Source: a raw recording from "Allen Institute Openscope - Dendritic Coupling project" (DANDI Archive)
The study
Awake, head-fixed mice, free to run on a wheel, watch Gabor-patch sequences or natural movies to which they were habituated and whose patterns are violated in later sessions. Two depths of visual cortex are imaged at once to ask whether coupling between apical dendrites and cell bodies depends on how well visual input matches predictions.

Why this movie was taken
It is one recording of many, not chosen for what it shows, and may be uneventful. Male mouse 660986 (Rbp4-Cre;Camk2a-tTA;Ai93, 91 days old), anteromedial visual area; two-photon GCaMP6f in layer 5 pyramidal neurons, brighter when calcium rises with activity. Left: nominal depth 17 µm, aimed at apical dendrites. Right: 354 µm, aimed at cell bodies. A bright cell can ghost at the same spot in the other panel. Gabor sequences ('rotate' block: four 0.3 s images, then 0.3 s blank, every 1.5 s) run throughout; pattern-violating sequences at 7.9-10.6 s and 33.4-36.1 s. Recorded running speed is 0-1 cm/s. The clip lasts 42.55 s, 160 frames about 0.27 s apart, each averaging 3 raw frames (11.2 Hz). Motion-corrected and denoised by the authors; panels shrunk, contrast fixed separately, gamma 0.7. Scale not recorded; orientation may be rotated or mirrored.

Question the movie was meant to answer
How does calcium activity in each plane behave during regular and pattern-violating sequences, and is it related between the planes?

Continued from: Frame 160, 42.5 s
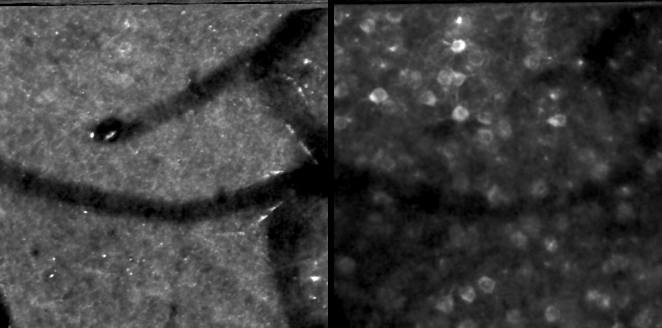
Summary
Layer 5 pyramidal neurons combine input to their basal dendrites and cell bodies with input to apical tufts in layer 1. Spikes and dendritic calcium spikes can link these compartments; GCaMP6f reports the resulting calcium, outlasting the spikes. Here somata fired sparsely and in turn: one by 0.5 s, two neighbours at 5.1–5.4 s and again at 11.0 s, and one to saturation at 19.0 s with calcium in its proximal dendrites. A compact structure, perhaps a trunk or soma cap, loaded repeatedly (22.5, 27.8 and 30.5 s). Most transients faded within one to two seconds, probably as pumps and exchangers cleared calcium. Tuft branches loaded in brief events, usually half a second or so: at 5.1–5.4, 8.6, 13.4, 16.1, 18.2 (the largest), 19.0, 23.0, 33.7 and 36.4 s. One beaded line of puncta lasted about a second near 26.8 s. A diffuse neuropil signal also rose and fell in both planes together, highest at 36.4–36.7 s, with smaller peaks near 13.4, 17.7, 21.7, 32.6, 39.6 and 40.7 s. Both planes ended near rest.

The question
The movie answers this partly. Deep transients numbered 16 around the first violating block and 5 around the second, both within the spread of equally long regular stretches (1 to 18). One soma loaded at both violating onsets (8.3 and 33.7 s) and otherwise only weakly at 24.9 s. The largest branch events came during regular sequences. Diffuse neuropil rose at the first violating onset and most strongly as the second block ended, but the first block ended without such a rise, and regular sequences brought comparable ones. The planes are related in time: their diffuse signals move together, and several branch events coincide with somatic bursts or compact deep spots (5.1–5.4, 13.4, 16.1, 18.2, 19.0, 23.0, 36.4 s). Elsewhere, almost all tuft transients of layer 5 cells also appeared in the soma, while about 40% of somatic ones faded before the tuft (PMC6974354). Here no branch can be traced to its soma, and soma ghosts reach a quarter to a third of the deep signal, so cell-by-cell coupling, and any effect of violation on it, remains undemonstrated.

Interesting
1. Long tuft branches loaded together by 18.2 s, peaking with two compact deep spots, and had nearly faded by 18.7 s; other branch groups peaked with bursting somata at 5.1–5.4 and 19.0 s. These could be dendritic calcium spikes or back-propagating bursts. I am confident of dendritic calcium, unsure of its source. Sparse labelling with imaging of tuft, trunk and soma, plus somatic recording, would separate these.

2. One soma fired at the onset of both violating blocks and almost nowhere else. If the fourth image is the altered one, as in an earlier experiment of this design (PMC10860604), it fired before the pattern broke, so tuning to those particular sequences, or chance among dozens of cells, may explain it. The repeat is clear; its cause is not. Many trials with known image content would test it.

3. Diffuse neuropil rose and fell in both planes together, most strongly at 36.4 s as the second violating block ended. Arousal or feedback could act on many tufts at once, and layer 5 axons may contribute. Confidence in the shared rise is high, in its neural origin moderate: light shared between planes, focus or blood volume could contribute. Pupil tracking, a calcium-insensitive reference fluorophore and many violating blocks would help.

